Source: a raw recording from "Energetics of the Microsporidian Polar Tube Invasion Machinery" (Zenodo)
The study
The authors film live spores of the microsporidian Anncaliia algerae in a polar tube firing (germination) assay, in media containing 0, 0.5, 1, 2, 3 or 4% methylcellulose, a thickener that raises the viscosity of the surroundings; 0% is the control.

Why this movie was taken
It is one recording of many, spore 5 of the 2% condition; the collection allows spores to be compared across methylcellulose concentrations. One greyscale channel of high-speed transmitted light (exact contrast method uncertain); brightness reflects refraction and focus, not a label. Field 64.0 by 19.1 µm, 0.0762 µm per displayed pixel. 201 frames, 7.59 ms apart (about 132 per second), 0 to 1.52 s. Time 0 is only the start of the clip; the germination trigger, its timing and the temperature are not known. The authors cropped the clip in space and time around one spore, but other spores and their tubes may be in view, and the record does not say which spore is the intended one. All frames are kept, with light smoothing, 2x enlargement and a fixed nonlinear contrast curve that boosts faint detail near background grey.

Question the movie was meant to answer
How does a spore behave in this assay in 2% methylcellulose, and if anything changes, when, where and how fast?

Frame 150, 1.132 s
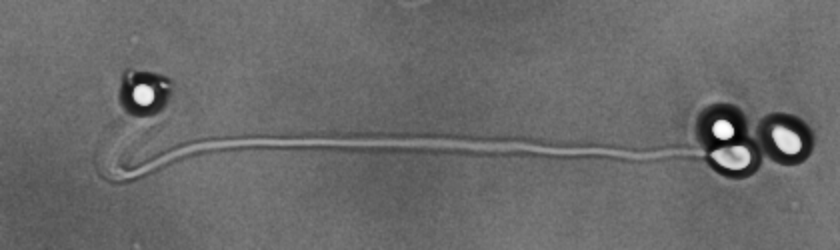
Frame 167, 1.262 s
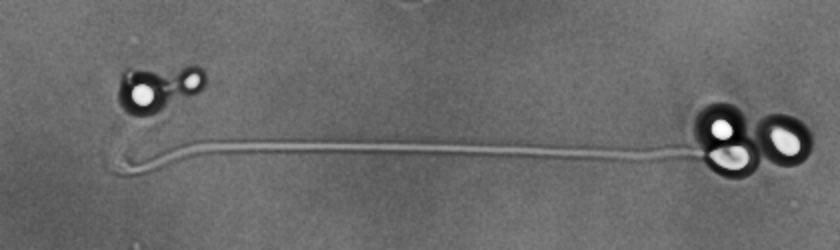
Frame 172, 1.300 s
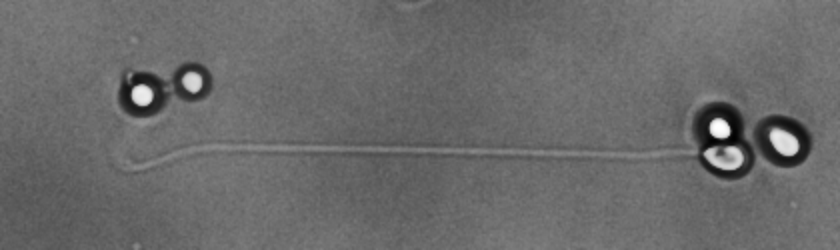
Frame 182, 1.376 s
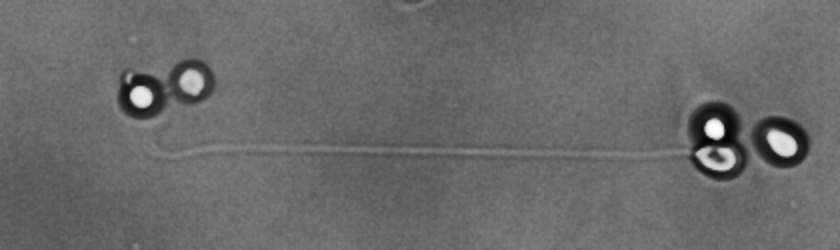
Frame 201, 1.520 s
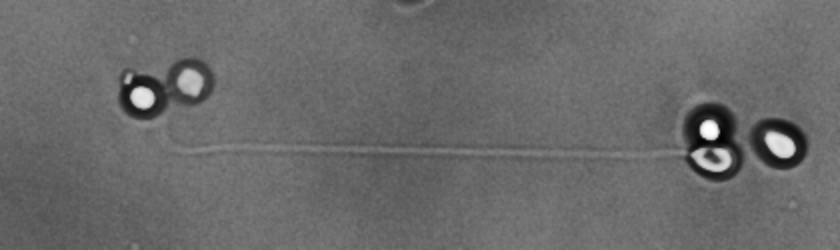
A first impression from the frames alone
Droplet growth implies either a very fast flow through the tube or swelling of the droplet outside it. Seen: the droplet appears within one frame interval at 1.239 s and its dark rim grows from about 2.2 to 3.0 µm between 1.262 and 1.300 s, then to about 3.5 µm by 1.376 s while its core dims. Inference: taking the rim as the edge, the first step adds about 8-9 µm³ in 38 ms, over 200 µm³/s. Through an assumed 0.2 µm wide lumen this means roughly 7 mm/s, more than twenty times the 300 µm/s tip speed. Assuming simple Poiseuille flow of a water-like fluid along about 60 µm, it would need a few atmospheres; a 0.1 µm lumen would need about sixteen times more. The tube may therefore dilate strongly during delivery, or much of the growth is water taken up by the droplet outside. The dimming core favours some dilution. The rim exaggerates size, so the absolute flow is uncertain.

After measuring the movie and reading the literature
Parasite droplet balloons as its tube empties
In one of six movies, a droplet at the tip of a fired microsporidian tube grew within about a tenth of a second to roughly the apparent size of a whole spore while the tube faded; the flow needed is several times lower than first estimated, and whether any of the volume is water taken up outside the tube is untested.

The test that would separate delivery from swelling, dry mass or an osmotic challenge, cannot be run on these files. What follows concerns one droplet in one movie; two of five other movies show a smaller tip body.

A microsporidian infects by firing a thin tube and sending its contents, the sporoplasm, through it. Here the fired tube loops under a solitary spore and its tip shows on the far side. A droplet appears there between frames 163 and 164 and swells over the next tenth of a second. The reader's diameters are reproduced. The same outer edge on an idle spore, however, gives 31.6 µm3 against a published 8.8; the darkest-rim edge gives 12.5. With the rim the early flow is 62-89 µm3/s, not over 200. Through 0.2 µm that is 2-3 mm/s and about 1 atm for a water-like fluid; through 0.1 µm, 14-22 atm. The source paper derives 60-300 atm but assumes a fluid fifty times thicker, which would demand a wider lumen. Tubes of 120-205 nm with cargo are published in other species. The flow alone therefore does not force swelling.

Tube fading near 1.28-1.29 s, a deepening dark patch in the fired spore, and droplet growth overlap. I infer delivery. A rough refraction proxy follows volume to frame 178, noisily. The droplet ends at 0.76-1.06 idle-spore volumes, while fixed germinated spores lose 0.37, which hints at added water outside or behind the cargo. Some 37% of rim volume comes after the tube has faded.

Several results weaken that hint. The adjacent solitary spore changes optically over frames 177-201, so late growth may be partly focus or tilt. The fired spore does not visibly shrink. Neither of the two other droplets keeps expanding, and three movies show none. Core dimming is undecided.

Processing matters. Each frame is a single-plane view, smoothed and passed through an unknown nonlinear contrast curve; sphere volumes assume roundness, and early frames are lobed. This could not create the droplet, but it can distort size and brightness. The authors' clips may end before emergence elsewhere.

The nearest paper opened, PMC10865828, reports N. bombycis sporoplasms enlarging from 1.96 to 2.97 µm over about ten minutes. What remains new is a finely timed growth curve in one A. algerae droplet. The cause of the growth is open.

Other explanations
1. All volume delivered through the tube, outside water replacing it in the spore, about 25%. For: tube and spore changes coincide; the spore does not visibly shrink; 62-90 µm3/s needs about 0.9-1.4 atm through 0.2 µm or 14-22 atm through 0.1 µm for water-like fluid, below the paper's 60-300 atm. Against: at the paper's 0.05 Pa s a 0.1 µm lumen needs over 700 atm and 0.2 µm about 45-68 atm; 37% of rim volume comes after the tube has faded.
2. Mainly osmotic swelling outside, about 20%. For: 2.0-2.8-fold excess over published spore loss; growth after the tube fades. Against: proxy tracks volume to frame 178; spore interior still changing to about frame 180; no continued expansion in 0 of 2 other droplets.
3. Largely optical (refocus, tilt or z-shift), about 8% for the whole growth and more likely for the late part. For: neighbouring solitary spore's bright area rises 339 to 409 over frames 177-201. Against: idle spore constant; growth from nothing in frames 164-176 with concurrent tube and spore changes.
4. Droplet belongs to the solitary spore, about 2%. Against: the tube loops beneath it and the stub emerges before the droplet; tube and fired spore change together.

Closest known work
Nearest: PMC10865828 (opened, passages): Nosema bombycis tubes 80-110 nm without vesicles, 120-205 nm with; nascent sporoplasm 1.96 µm, 2.97 µm by about 10 min, likened to bubble-blowing. Same direction, similar final size; other species and far slower sampling. Left as new: only a growth curve at 7.6 ms steps in one A. algerae droplet, alongside tube fading.
PMC10942582 (opened, passages): same dataset; cargo expulsion and spore volume loss; no droplet growth curve found.
PMC7526891 (opened, passages): A. algerae cargo emergence at about 1.6 s and reduced wave amplitude as cargo emerges; no droplet volume found.
PMC10931468 (opened, passages): Vairimorpha necatrix tubes 60-190 nm, wider when cargo-filled; static snapshots.
PMC7021473 (opened, passages): N. bombycis sporoplasm 2.7-5.2 µm just after extrusion; no time course.
Frixione et al. 1992, cited in these papers for sporoplasm expulsion dynamics, was not readable and may hold a comparable measurement.

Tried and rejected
Outer half-depth edge as true size: overstates idle spore volume about 3.6-fold. Core dimming as proof of dilution: undecided, depends on the unknown contrast curve. Tube-dimming front as a flow speed: the spore-side stretch at x=540-580 leads by about 20 ms at the 75% level, but half-times are not ordered along the tube and the tube straightens, so no speed is claimed. Refraction proxy: weak clue only. Mid-tube drop in 0% spore 7 at frames 243-244 (34.9 to 10.3) is in a fixed crop and may be tube movement, so it is not counted. My earlier statement that neighbouring spores were unchanged is withdrawn for the solitary spore.

